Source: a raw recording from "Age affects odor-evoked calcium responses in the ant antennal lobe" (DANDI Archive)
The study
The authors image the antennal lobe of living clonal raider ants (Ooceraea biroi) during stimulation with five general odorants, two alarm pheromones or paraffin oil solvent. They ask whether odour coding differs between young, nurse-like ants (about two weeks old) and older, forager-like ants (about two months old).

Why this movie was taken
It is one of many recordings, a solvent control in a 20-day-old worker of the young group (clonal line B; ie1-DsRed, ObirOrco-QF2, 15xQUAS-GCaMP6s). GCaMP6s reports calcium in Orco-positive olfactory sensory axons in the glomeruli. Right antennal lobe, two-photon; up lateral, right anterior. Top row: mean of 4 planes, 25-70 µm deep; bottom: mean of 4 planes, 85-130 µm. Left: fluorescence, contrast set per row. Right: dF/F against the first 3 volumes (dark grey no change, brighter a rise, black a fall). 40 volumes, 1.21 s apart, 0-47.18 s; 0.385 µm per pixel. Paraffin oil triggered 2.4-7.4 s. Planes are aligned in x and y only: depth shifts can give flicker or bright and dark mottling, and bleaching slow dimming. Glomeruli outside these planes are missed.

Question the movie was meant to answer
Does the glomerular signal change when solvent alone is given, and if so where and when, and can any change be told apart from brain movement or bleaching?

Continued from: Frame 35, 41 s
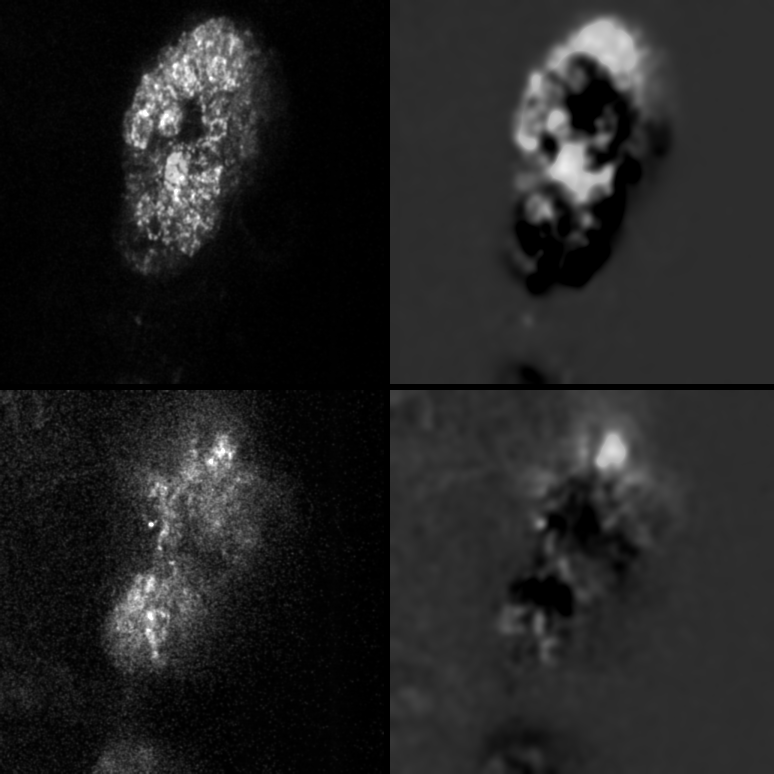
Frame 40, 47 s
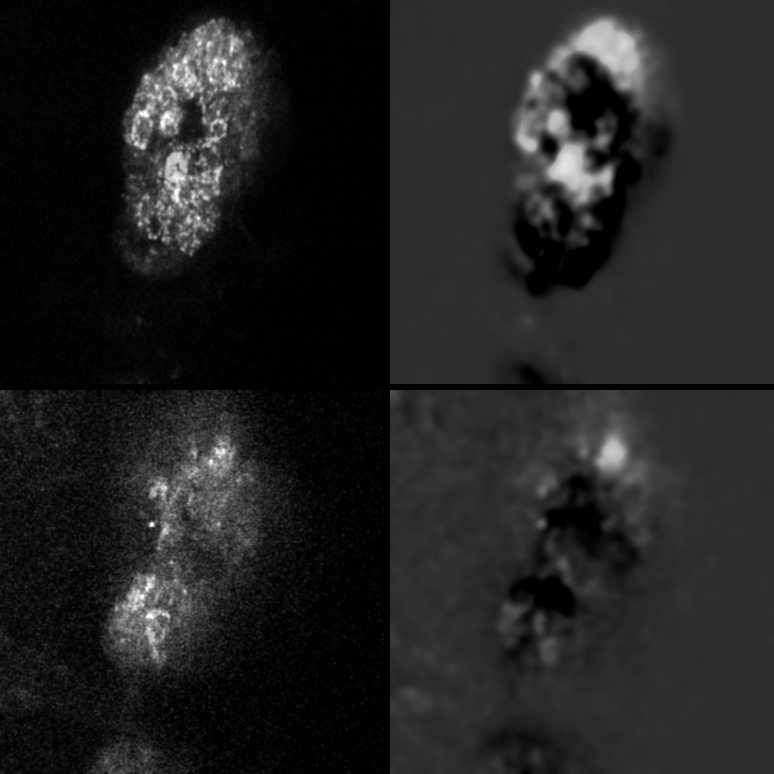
The antennal lobe ends the recording close to the position it held at 0 s, probably still shifting slowly in depth or tilt, with no sensory response attributable to paraffin oil. In the shallow planes, the small posterior glomerulus near the medial end steadily loses its dF/F rise, most of it after 44 s, leaving a faint ring. Meanwhile the rimmed glomerulus on the posterior edge becomes slightly sharper. Its rise and fall over about 20 s could be a slow bout of spontaneous firing, but focus drift would look the same.

In the deeper planes, a looped axonal process becomes clearer in the medial cluster while the lateral tip loses about a third of its gain since 41-42 s and still stays well above its 0 s level. Fading terminals beside newly resolved ones again suit focus change better than bleaching alone.

The large shallow rises persist about 40 s after the puff, the central one nearly unchanged and the lateral one slowly reduced. Both matched these places before the trigger, so the displaced baseline volumes are their cause. A weak or brief response cannot be excluded, particularly around 2-4 s, when the lobe swung back as paraffin oil was triggered.

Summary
Orco-positive sensory neurons send axons from the antenna to antennal lobe glomeruli, where they synapse onto projection neurons and local interneurons. GCaMP6s reports calcium in these terminals, so the movie reads lobe input. The main event is mechanical. The lobe lurches by 1 s, before the paraffin oil trigger. Its shallow tissue slides medially by roughly 10 µm and is cut at a different level; the deeper tissue is nearly restored by 2 s, and the shallow glomeruli and unlabelled core are back by 4 s.

Two of the three baseline volumes therefore show displaced tissue. The large shallow lateral and central dF/F rises are already present at 0 s. The central one stays near +160% to the end, while the lateral one declines slowly from about +97% at 5 s to +70%.

From 5 s the shallow glomeruli stay nearly still; one small glomerulus near the medial end gains modestly from 28 s, peaks near 40 s and fades. Deeper, the medial cluster dips at 13 s, partly recovers by 17 s and keeps a low lateral band. Different axons become distinct at different times, probably through slow depth drift or tilt. The deep lateral tip brightens at 4 s, weakens until about 12 s, then climbs with fluctuations to a peak near 41-42 s.

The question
The movie answers partly. The signal changes strongly, but no glomerulus shows a rise and fall attributable to paraffin oil. The strongest evidence is that the shallow pattern at 0 s, before the trigger, recurs almost unchanged from 5 s to 47 s. At 1 and 2 s recognisable glomeruli are carried medially with the core, identifying brain movement and a faulty baseline. Compared with 0 s alone, the shallow lobe during the puff is about 6% dimmer and the deeper tissue about level, apart from a single-volume rise of about 6% at 4 s. By the same comparison, isopropanol given to this ant raised both depths by about 20-30% at 4.8 s, before a lurch of its own, so a response that broad would have shown. Two other ants given solvent also showed no broad rise. Bleaching may contribute to the slow dimming, but cannot explain the reversals or rises.

The deep lateral tip is least certain: it exceeds its 0 s level at 4 s, but it weakens during delivery and is brightest more than 30 s after the puff. Weak, brief or out-of-plane responses remain possible, especially at 2-4 s.

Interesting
1. The lobe shifts and returns within about 3 s. Similar lurches appear in this ant's propionic acid recording at about 31, 40 and 46 s, long after the odour, so it can move without a concurrent puff. A muscle contraction or a haemolymph pressure pulse could drive it. I am confident of the movement, but not of its source. Faster volumes with video of the antennae and mouthparts, or muscle recordings, would test it.

2. Some glomeruli have bright axonal rims, while the large central one looks more evenly filled. Yet the same central glomerulus appears as a sharp ring at 2 s, when the lurch cuts it at another level, so the plane of section explains at least part of the contrast. Whether glomeruli also differ in how axons fill them is open. Fixed, high-resolution stacks labelling sensory axons, projection neurons and synapses would decide.

3. The deep lateral tip rises to about twice its 0 s brightness by 41-42 s while the deep medial cluster dims. Spontaneous sensory activity could contribute, but axons entering focus are more likely, so my confidence in activity is low. Long stimulus-free recordings with a calcium-independent axonal marker and three-dimensional registration, then antennal nerve silencing, would separate them.

